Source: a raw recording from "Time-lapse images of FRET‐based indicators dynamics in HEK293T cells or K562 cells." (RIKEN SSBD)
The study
Clustered protocadherins are cell-surface adhesion proteins involved in neuronal self-recognition. Two HEK293T populations were transfected separately, mixed and imaged live 24 h later by confocal microscopy (60x, one plane). Here one expresses mouse protocadherin γB2 with the FRET donor mTurquoise2 in ectodomain EC1, the other γB2 with the acceptor Venus in EC5; both lack the intracellular domain and have optimized linkers.

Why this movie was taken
It is one of many close-ups of single donor-acceptor contacts, made to compare original with optimized linkers and matched with mismatched pairs; this is a matched pair. Top, cyan: donor (405 nm excitation). Bottom, yellow: acceptor excited directly at 515 nm, not a FRET channel. Both show the same 27.6 x 7.2 µm field. There are 60 frames, about 1.05 s apart, 0 to 61.7 s. Between frames 10 (9.3 s) and 11 (10.5 s), a full-power 515 nm pulse was aimed at an undrawn 2.8 µm circle, about 73% from left and 48% from top of each panel, to bleach Venus. In this assay, local donor brightening would indicate FRET. Contrast is fixed per channel; light smoothing, no drift or fading correction; the brightest donor pixels saturate.

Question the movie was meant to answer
Does donor or acceptor signal at the contact change after the pulse, and if so where, when and for how long?

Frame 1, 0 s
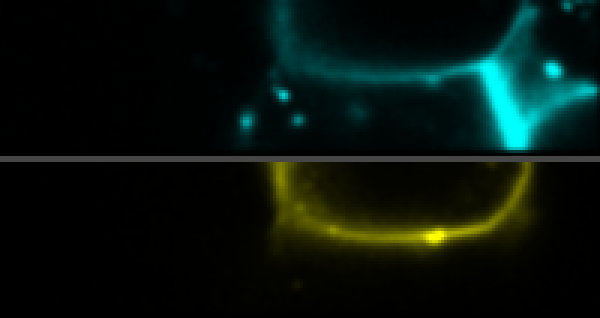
Clustered protocadherins such as γB2 bind identical partners on neighbouring cells. In other work, the first four ectodomains (EC1-EC4) pair antiparallel across the gap, which should bring mTurquoise2 on EC1 of one cell near Venus on EC5 of its partner. If they are close enough for FRET, excited donor passes energy to Venus and is dimmed, so destroying Venus should locally brighten the donor. Venus could later return if unbleached molecules diffuse in, although trans-binding may slow them.

Before the pulse, the Venus-expressing cell carries γB2 around its whole visible edge, while its interior is dark. A thinner donor signal follows the same edge, consistent with donor-cell membrane pressed against it, though one confocal plane cannot resolve the gap. Along the lower contact, a Venus-rich punctum coincides with a small donor spot. This is probably a local γB2 cluster, or possibly a membrane fold, and it lies within the stated bleach target.

The saturated donor band branching from this contact has no matching Venus, so it is probably an interface between two donor cells, where both membranes contribute and matched γB2 may accumulate. It cannot report FRET. The isolated donor puncta are probably vesicles or membrane fragments. Colocalization alone does not establish FRET; the pulse provides that test.

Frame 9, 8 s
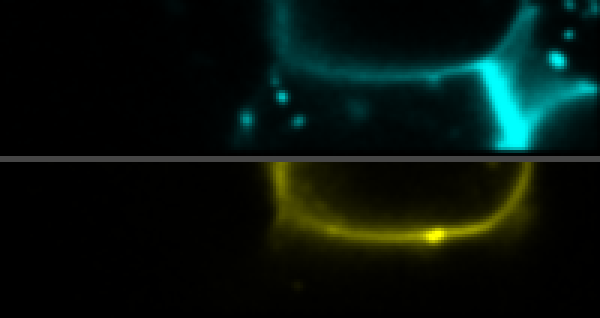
The donor-acceptor contact is in a steady state before the pulse. Venus-γB2 keeps outlining its cell, and the Venus-rich punctum stays in place with its weaker donor partner. This persistence favours a stable γB2 cluster or anchored membrane fold over a passing vesicle. Neither channel changes clearly at the contact, giving a fair baseline for the bleach, although this stability says nothing about FRET.

Trafficking continues around it. In the donor cell to the right, the large punctum drifts about half a micrometre and smaller ones wander or enter the plane, supporting intracellular vesicles that carry γB2. The lower end of the donor-donor interface widens on one side from about 5 s and stays wide, perhaps as a membrane fold or vesicle moves into focus.

One donor punctum left of the contact has a faint Venus match that brighter neighbours lack, so simple bleed-through is unlikely. It may be a fragment carrying both partners.

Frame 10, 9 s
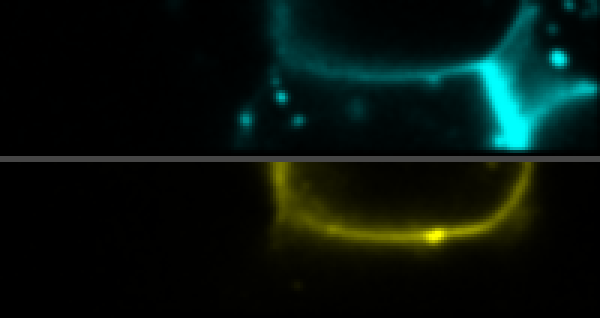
The contact is still at steady state in this last frame before the pulse. The Venus-rich γB2 punctum and its weaker donor partner hold their place on the lower contact, and neither changes beyond frame-to-frame flicker. Any abrupt, lasting change here in the next frame can therefore be judged against a steady local baseline.

Only the compartments around the contact move. In the right-hand donor cell the large γB2 punctum barely shifts, while a small one near it disappears from its place and a dimmer one appears about 0.7 µm away. If these are the same vesicle, the step would fit motor-driven transport along microtubules, but one vesicle leaving the plane as another enters would look the same. The foot of the donor-donor interface keeps its side bulge, now slightly more distinct, probably a fold or vesicle against the membrane. With no matching Venus there, this is local membrane movement rather than FRET.

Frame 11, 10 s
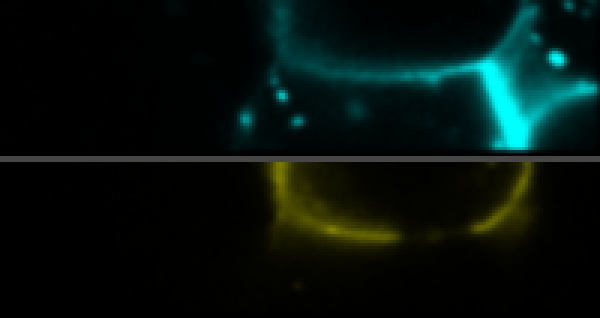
The pulse has destroyed the acceptor, and the donor facing it brightens at once: γB2 molecules on the two cells are close enough here for FRET. Venus drops to about a tenth along the lower contact, in a gap about 3.7 µm wide at half depth, somewhat wider than the 2.8 µm target. In the same frame mTurquoise2 rises by about 20% along this stretch, small spot included, against 1-2% flicker before the pulse and about 1% change farther along the contact. The donor outline runs unbroken through the gap, so Venus was bleached rather than lost by detachment or internalization. A faint Venus remnant stays where the punctum was, probably surviving fluorophores in a dense cluster.

Losing the acceptor releases donor from quenching, as expected if trans pairing holds EC1 of one cell near EC5 of its partner. In other work, strong yellow excitation can itself brighten some cyan proteins by 10-15% (PMC3072413), but mismatched recordings from this study change little after the same pulse, so that artefact can explain only a small part.

In the right-hand donor cell, a small punctum again vanishes and another appears nearer the contact, consistent with continued vesicle traffic.

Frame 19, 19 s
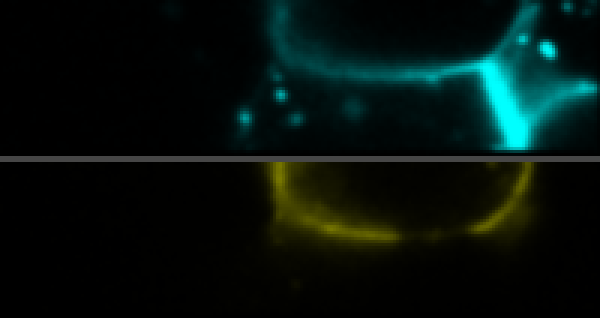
The released donor stays bright. Nine seconds after the pulse, mTurquoise2 along the gap is still about 23% above its level just before it, with little change in the contact beyond, so this is a lasting dequenching rather than a flicker. It persists because Venus stays dark: the gap regained only about 2% of its original signal in the first couple of seconds, then stopped, and its width and abrupt ends are unchanged.

Most Venus-γB2 is therefore nearly immobile on this timescale. In other cells, freely diffusing membrane proteins typically spread a micrometre or more in this time. Its missing intracellular domain rules out an anchor on its own tail. Matched trans-binding is a tempting explanation, but contacts with a mismatched partner in this study keep similar gaps, so lateral assembly of ectodomains or trapping by the membrane skeleton may do much of the holding. E-cadherin at junctions is partly trapped without adhesion (PMC4728362).

The fragment left of the contact dims and shifts slightly in both channels together, supporting one body carrying both partners. In the right-hand donor cell, the large punctum creeps about 0.6 µm toward the acceptor cell, consistent with slow vesicle movement.

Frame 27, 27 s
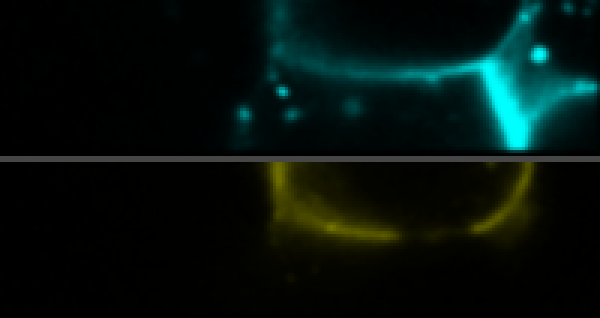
The bleached patch of γB2 is still not exchanging with its surroundings, and the donor facing it stays released. About 17 s after the pulse, the Venus gap keeps its width and sharp ends, and mTurquoise2 along it remains about 21% brighter than before, while the contact beyond has changed by under 3%. The matching persistence of both signals supports continued apposition of the two cells' γB2 across the gap, with bleached acceptors still in place.

Vesicle traffic is livelier. In the right-hand donor cell, a small punctum closes on the large one from about 19 s and by 22 s is indistinguishable from it. A small punctum reappears beside it at 24 s, and by 26 s one lies about 1.4 µm away near the acceptor-cell contact. This could be transient docking followed by motor-driven transport, or separate vesicles crossing the plane.

The bulge at the foot of the donor-donor interface disappears by about 22 s, so it was a temporary fold or vesicle. The dual-labelled fragment again shifts in both channels together.

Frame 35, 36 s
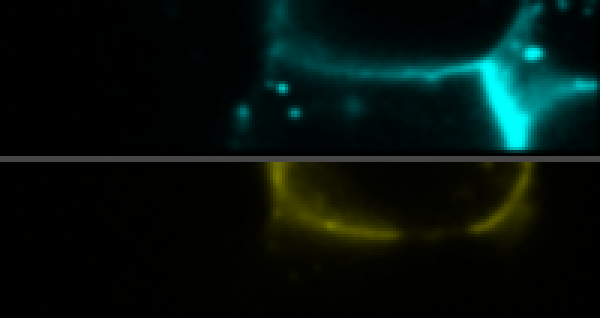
The contact still exchanges almost no γB2 along its length, and its donor remains dequenched. About 26 s after the pulse, the Venus gap keeps abrupt ends, and mTurquoise2 along it is still about 21% above its earlier level, or about 26% away from the small spot. That spot stands out less from its neighbours, so its cluster or fold is probably leaving the plane or dispersing. The unbleached Venus flanks have faded by about 13% since the pulse, probably from imaging light; allowing for this, the gap still shows no further recovery.

The clear movement is vesicle traffic in the right-hand donor cell. A small punctum near the acceptor-cell contact moves about 1.3 µm along that contact between 28 and 30 s. This burst, above half a micrometre per second, fits motor-driven transport; it then lingers, backs off about 0.3 µm by 35 s and dims. It probably drifts out of focus, since no local membrane brightening suggests fusion. The large punctum moves about 0.3 µm toward the contact and elongates by 35 s, perhaps a stretching compartment or two unresolved vesicles.

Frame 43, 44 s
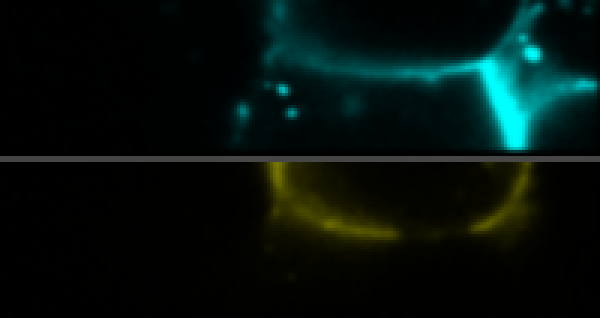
The contact remains locked in place: about 34 s after the pulse, the Venus-γB2 gap still ends abruptly and has not recovered. Donor along the gap keeps a gain of about 22%, against about 4% in the contact beyond, so most of the rise remains local. Dark acceptors thus continue to leave their donor partners unquenched, which extends the evidence both for γB2 proximity across the contact and for slow exchange along it.

In the right-hand donor cell, the dim spot near the acceptor-cell contact stays faint from 36 to 41 s, sharpens abruptly at 43 s, then moves about 0.4 µm along the contact by 44 s. If it is the small vesicle that dimmed at 35 s, its return supports drift out of focus rather than fusion; a new vesicle entering the plane is also possible. The large punctum becomes compact by 41 s, then stretches in a new direction without visibly splitting, which fits a tumbling or deforming compartment, or two unresolved vesicles shifting.

The dual-labelled fragment again shifts slightly in both channels.

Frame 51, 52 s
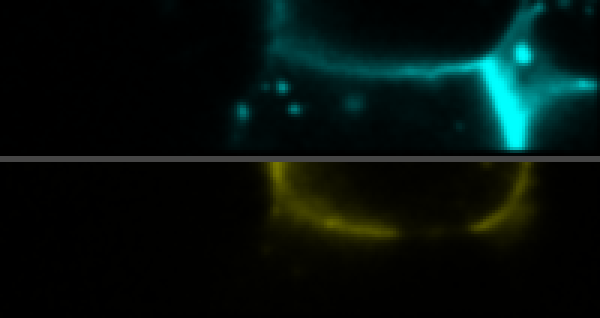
The contact is still locked: about 42 s after the pulse, Venus-γB2 has not refilled the gap, and the donor facing it is still about 18% above its earlier level. The gain holds near 24% on either side of the small spot, whereas the spot's excess over its neighbours has shrunk to roughly a third of what it was. The slight fall in the average therefore comes from this one cluster or fold dispersing or leaving the plane, rather than from renewed quenching by incoming Venus. The flanking Venus has faded by about a fifth since the pulse, probably from imaging.

In the right-hand donor cell, the small vesicle beside the acceptor-cell contact moves about 0.4 µm along it by 45 s and lingers. It backs up by 49 s, jumps forward about 0.6 µm by 50 s, then is lost from view by 52 s. If one vesicle, these reversals fit opposing microtubule motors. The large punctum shifts about 0.4 µm toward the contact without splitting, which favours one deformable compartment. A faint spot enters the lower donor cell at about 51 s, probably another vesicle reaching the plane.

The dual-labelled fragment jumps about 0.2 µm around 51 s in both channels, and its Venus falls by about half.

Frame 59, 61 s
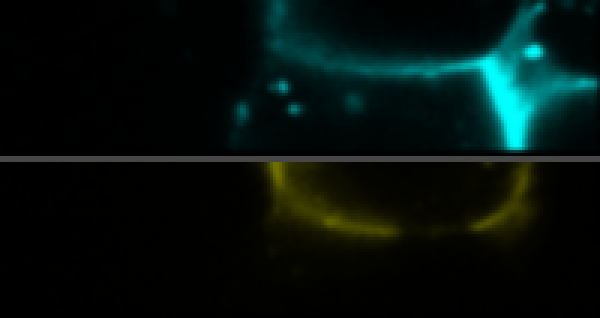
The contact ends much as the pulse left it, with acceptor dark and donor released. About 51 s after bleaching, Venus-γB2 still stops abruptly on both sides of the gap, and mTurquoise2 along it remains about 18% brighter than before, about 25% away from the fading small spot. The contact beyond is up by only about 4%. A local step that lasts this long fits lost FRET between γB2 on the two cells.

Exchange over this minute is very slow, but adhesion as the cause remains an inference. This movie has no bleached free membrane for comparison, and mismatched contacts from the same study keep similar gaps.

In the right-hand donor cell, the large punctum reverses: from about 56 s it moves roughly 0.5 µm away from the acceptor-cell contact, stretching along its path without splitting, consistent with a deformable compartment under motor pull. The faint spot in the lower donor cell fades, probably leaving focus. The dual-labelled fragment's donor stays in place, and its Venus is now too weak to follow reliably.

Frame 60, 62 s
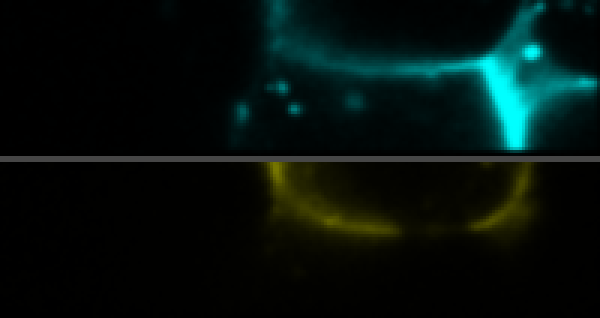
The system did not visibly change in this last second. Venus-γB2 still stops abruptly on both sides of the gap, and the donor running through it keeps its gain. In the right-hand donor cell, the large punctum shifts by no more than about 0.1 µm, so its latest move away from the contact has paused, and the dual-labelled fragment's donor stays put.

At this matched contact, then, the pulse removed Venus locally and at once, and donor on the facing membrane brightened in the same place, in the same frame and for the remaining 51 s. This is the expected signature of FRET between EC1 and EC5 tags on opposite cells, and it supports trans pairing of γB2. The rise of about a fifth understates transfer within pairs, because unpaired donor and surviving Venus dilute it. The persistent gap shows that most γB2 barely exchanges along the contact, though what holds it is not settled.

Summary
Matched γB2 ectodomains on two HEK293T populations lie within FRET range across this contact. Venus-γB2 outlines the acceptor cell, and donor-γB2 from neighbouring cells follows the same edge, with a cluster or fold rich in Venus on the lower contact. From 0 to 9.3 s this contact held steady. By 10.5 s the pulse had cut Venus to about a tenth across a gap about 3.7 µm wide, and the donor facing that gap brightened by about a fifth. Both changes lasted to 61.7 s. Trans pairing between EC1-EC4 of the two cells, which places the EC1 and EC5 tags close together, explains this best. The gap kept abrupt ends, so most γB2 barely exchanged along the contact. These constructs lack the intracellular domain, so their own tails cannot anchor them. The Venus flanks dimmed gradually, probably from imaging light.

Around this contact, donor-bearing puncta in the right-hand cell, probably vesicles, kept moving. The large one crept toward the contact from about 10 s until about 52 s, then retreated from about 56 s.

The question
Acceptor: yes. Venus falls sharply between 9.3 and 10.5 s along the lower contact, at the stated target. It regains only about 2% of its original signal within a couple of seconds and stays low to 61.7 s.

Donor: yes. In the first frame after the pulse, mTurquoise2 rises by about 20% along the same stretch, against 1-2% flicker before it and about 1% change in the contact beyond. It averages 23% up over the first five frames, and about 18% at the end. The late decline comes from the small donor spot, which fades; either side of it the gain holds near 25%, while the contact beyond is up by about 4%.

The movie therefore shows acceptor-dependent donor dequenching, with an apparent transfer efficiency of about 19%, diluted by unpaired donor and surviving Venus. Strong yellow light can brighten some cyan proteins directly by 10-15% (PMC3072413), but three mismatched recordings from this dataset changed by only 0-6% after the same pulse, whereas two other matched ones rose by 21-30%.

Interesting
1. Most γB2 looks nearly immobile. Gap ends that hardly blur in 51 s suggest diffusion below roughly 0.001 µm²/s. Immobility is fairly sure, but adhesion as its cause is not: mismatched contacts keep similar gaps, and junctional E-cadherin can be trapped without adhesion (PMC4728362). Bleach free membrane, and test mutants in trans-binding or lateral assembly.

2. The donor-donor interface is far brighter than the donor-acceptor contact. γB2 may concentrate where both cells carry it, but two labelled membranes, unequal expression or a favourable tilt could suffice, and quenching lowers the donor at the mixed contact. Confidence in accumulation is low to moderate. Compare interface signal with the summed free membranes in z-stacks, using binding mutants as controls.

3. A donor punctum left of the contact carries faint Venus and moves in both channels together until about 51 s, when its Venus halves. It could be a torn-off adhesion or a bound complex taken up by one cell. Confidence is low, because Venus is near background. Track it with a membrane dye and a pH-sensitive tag, and block endocytosis.

